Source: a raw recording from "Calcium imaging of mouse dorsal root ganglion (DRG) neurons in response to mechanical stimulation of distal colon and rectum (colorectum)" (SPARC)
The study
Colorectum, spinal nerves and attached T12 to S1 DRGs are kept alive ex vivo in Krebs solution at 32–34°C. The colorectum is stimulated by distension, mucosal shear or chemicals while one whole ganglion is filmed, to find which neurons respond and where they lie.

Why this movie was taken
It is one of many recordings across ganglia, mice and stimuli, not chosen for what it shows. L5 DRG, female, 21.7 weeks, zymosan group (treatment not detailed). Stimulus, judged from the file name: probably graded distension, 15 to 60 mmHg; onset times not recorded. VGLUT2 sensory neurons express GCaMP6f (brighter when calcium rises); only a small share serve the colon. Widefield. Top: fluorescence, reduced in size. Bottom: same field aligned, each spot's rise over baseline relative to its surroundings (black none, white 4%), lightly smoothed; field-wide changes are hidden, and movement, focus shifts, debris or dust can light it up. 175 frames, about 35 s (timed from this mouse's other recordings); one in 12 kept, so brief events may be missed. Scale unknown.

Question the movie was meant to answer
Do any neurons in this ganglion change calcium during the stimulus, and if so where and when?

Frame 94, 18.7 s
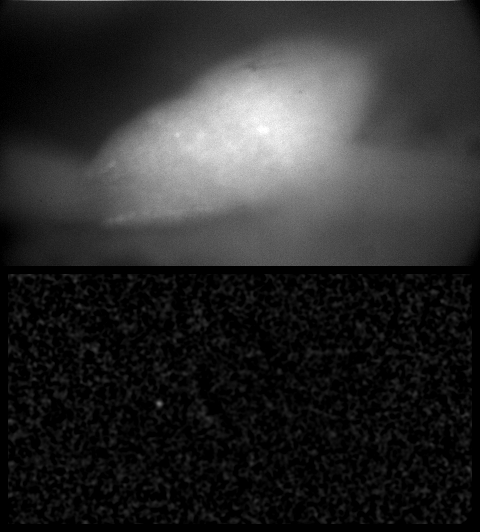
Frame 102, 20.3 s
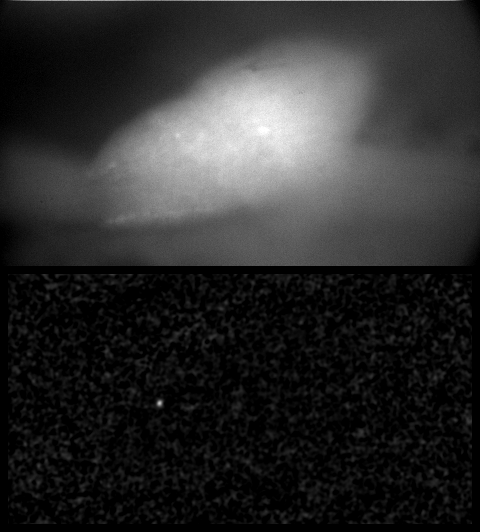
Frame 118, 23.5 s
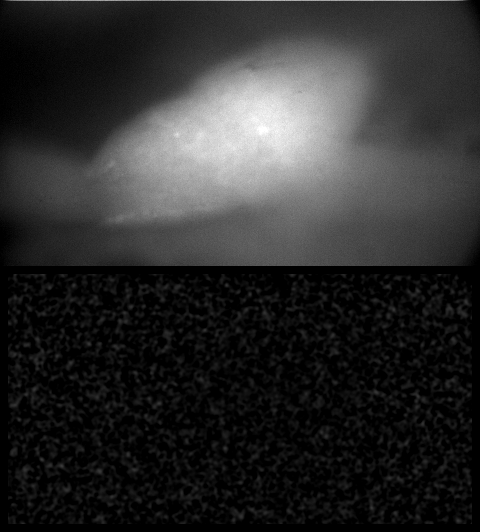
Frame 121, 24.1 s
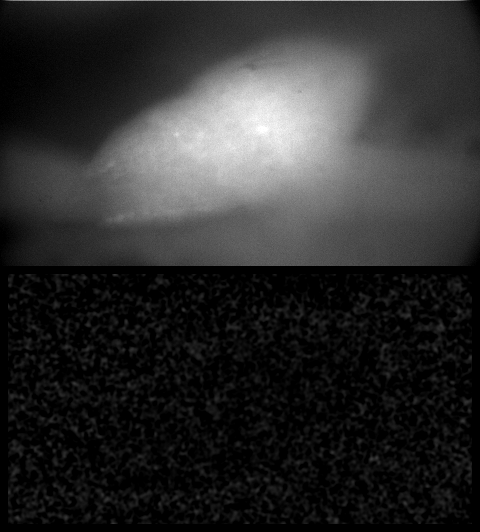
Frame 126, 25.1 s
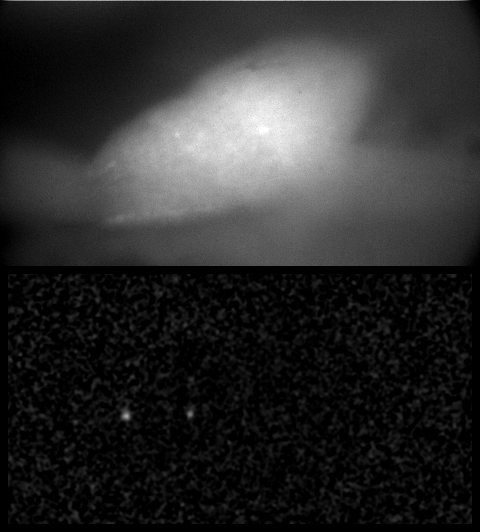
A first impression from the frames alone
Strongest neuron fires at the onset of the third step but not in the fourth. Seen: a compact soma signal appears at 18.7 s, is strong by 18.9–19.9 s, fades through 21.9–22.9 s and is gone by 23.5 s. Nothing appears there from 24.9 s onward. The notes place the third field dimming within 0.2 s of its onset. A threshold-coded afferent should respond again to a stronger stretch. Inference: the gap between steps is only about 1.5 s, so adaptation or use-dependent inactivation at the ending could silence it. Other options are that the third step caught a particular wall geometry or contraction, that the pressures did not simply ascend, or that the timing is chance.

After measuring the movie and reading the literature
One nerve cell fires once, at third stretch
In one film of a mouse sensory ganglion during four apparent stretches of the gut, one cell lit up once, as the third stretch began, and stayed dark in the fourth; with one event, no repeat and weak signs of earlier activity, a chance burst is at least as likely as a response to the gut.

The decisive tests are missing: there is no second distension in this focal plane, no pressure log, no unstimulated film and no colon label. What can be claimed is one burst, in one cell, at one of four steps.

That burst is real. The movie carries its own stimulus clock: the field dims and the ganglion shifts during four holds of about 5 s, with rests of 1.4-1.9 s. Cell B sits at baseline in steps 1 and 2, jumps from 0.1% to 3.0% in the frame where step 3 begins, peaks at 6.4% and fades while the tissue is held still. In step 4 its mean is -0.13 ± 0.08%, with unchanged sharpness and two bright neighbours. These values come from the top-panel pixels, not the processed panel, so smoothing did not create them. The one-in-12 sampling limits timing to 0.2 s.

Its meaning is open. B is slightly bright when filming starts. The effect is specific to this cell and movie (0.0002 of ganglion pixels are as high), but without the first frame its size, 0.79%, is no more than the noise maximum anywhere. It hints at earlier firing; an unrecorded distension could also have caused it. B is silent in a shear run in the same plane, as a chance burster or a pure stretch cell would be. Another neuron, D, bursts once in three of four recordings with a similar duration, none at a stimulus onset; yet two bursts fall within shear flow and one just before a step ends, so D is not proven spontaneous. The two 'step 4' cells begin to rise one or two frames before the step is visible, and one also fires late in step 1. Either step-locking in this movie is loose, or dimming lags pressure slightly.

Against chance, B's onset and the step share a frame: 7% for a single event, 26% for at least one of four events in the movie. Suggestive, not decisive.

The nearest paper, in the same kind of preparation, found 7 of 791 colorectal afferents in L5, all high-threshold, a class expected at 30, 45 and 60 mmHg. B fits neither published distension class. Spontaneous transients in lumbar ganglia are already documented. The source paper covers another cohort, and the parts read do not describe such a cell.

My reading, inferred: a real burst, most likely spontaneous or loosely related to the stimulus (about 50%); evoked with adaptation about 22%; a contraction at step 3 about 15%. Repeated identical steps with long and short rests, pressure logging and unstimulated filming would settle it.

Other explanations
1. Evoked by step 3 in a rapidly adapting or fatigable ending, then silenced by the 1.4 s rest (first reader): about 22%. For: same-frame onset, decay during the hold, short gap. Against: one event, no pressure log; an equally short rest before step 3 (about 1.8 s) cannot be compared because B did not fire in step 2. Rapid adaptation is described for mesenteric splanchnic afferents, slower adaptation for pelvic muscular ones.
2. Evoked by a contraction or wall shape peculiar to step 3: about 15%. Untestable here.
3. Tug on the ganglion or nerve firing the neuron directly: about 8%. For: tissue moves in that frame. Against: in Lyr3 step 4 moves the ganglion most. In main, step 4's true shift was not measured: the deposited frames appear already shifted (blank right edge) and speck tracking failed. Poking vessels in normal DRG failed to evoke firing.
4. Artefact of movement, focus or dust: about 3%. Against: compact, decays during a steady hold, no dust mark there in main.
5. Step-4 response missed (defocus, alignment, one-in-12 sampling): about 2%. Sharpness equal, neighbourhood searched; a burst like that in step 3 would not be missed.

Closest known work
Nearest: PMC6513768 (opened by passages). Same: ex vivo colorectum-DRG GCaMP6f with graded distension; 7 of 791 colorectal afferents in L5, all high-threshold. Differs: classes assume response at higher pressures; no one-step cell in passages read. What is left as new: one L5 cell with one burst at one middle step, cause unknown.
PMC7991386 (opened): same method and classes; same difference.
PMC11017743 (opened by passages): spontaneous GCaMP6s transients in L4 DRG, 7.9% of neurons in saline controls, 23.9% in arthritis (not significant, P = 0.29). Same kind of event as the favoured reading; differs: in vivo, joint or paw inflammation.
PMC6288476 (opened by passages): adaptation of splanchnic and pelvic afferents; review, no DRG imaging of this.
PMC12140901 (opened by passages): mechanical triggering inside nerve-injured DRG; absent in normal DRG.
PMC3791392 (opened by passages): stretch-activated calcium in colon endings; no match found.

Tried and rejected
Dust or movement artefact: rejected. A fixed raw bright structure near B's position exists in the S1 movie, but that is another ganglion and B's position is unremarkable in main. Loss by defocus or drift in step 4: rejected. Start-up artefact as cause of B's early elevation: B-specific, but its size is near the noise maximum. Simultaneous second focal plane: the Lyr3 distension has other step times (6.4, 12.9, 19.1, 25.5 s), so it is a separate run. Search for similar cells in S1_0414 and L5_0602: dominated by dust rings and shifts, no count possible; one compact S1 spot bursts at 4.2, 9.3 and 17.1 s and is then silent, with step times uncertain. Dark-speck tracking for step 4's displacement failed. Literature on short-rest decrement: no direct match.

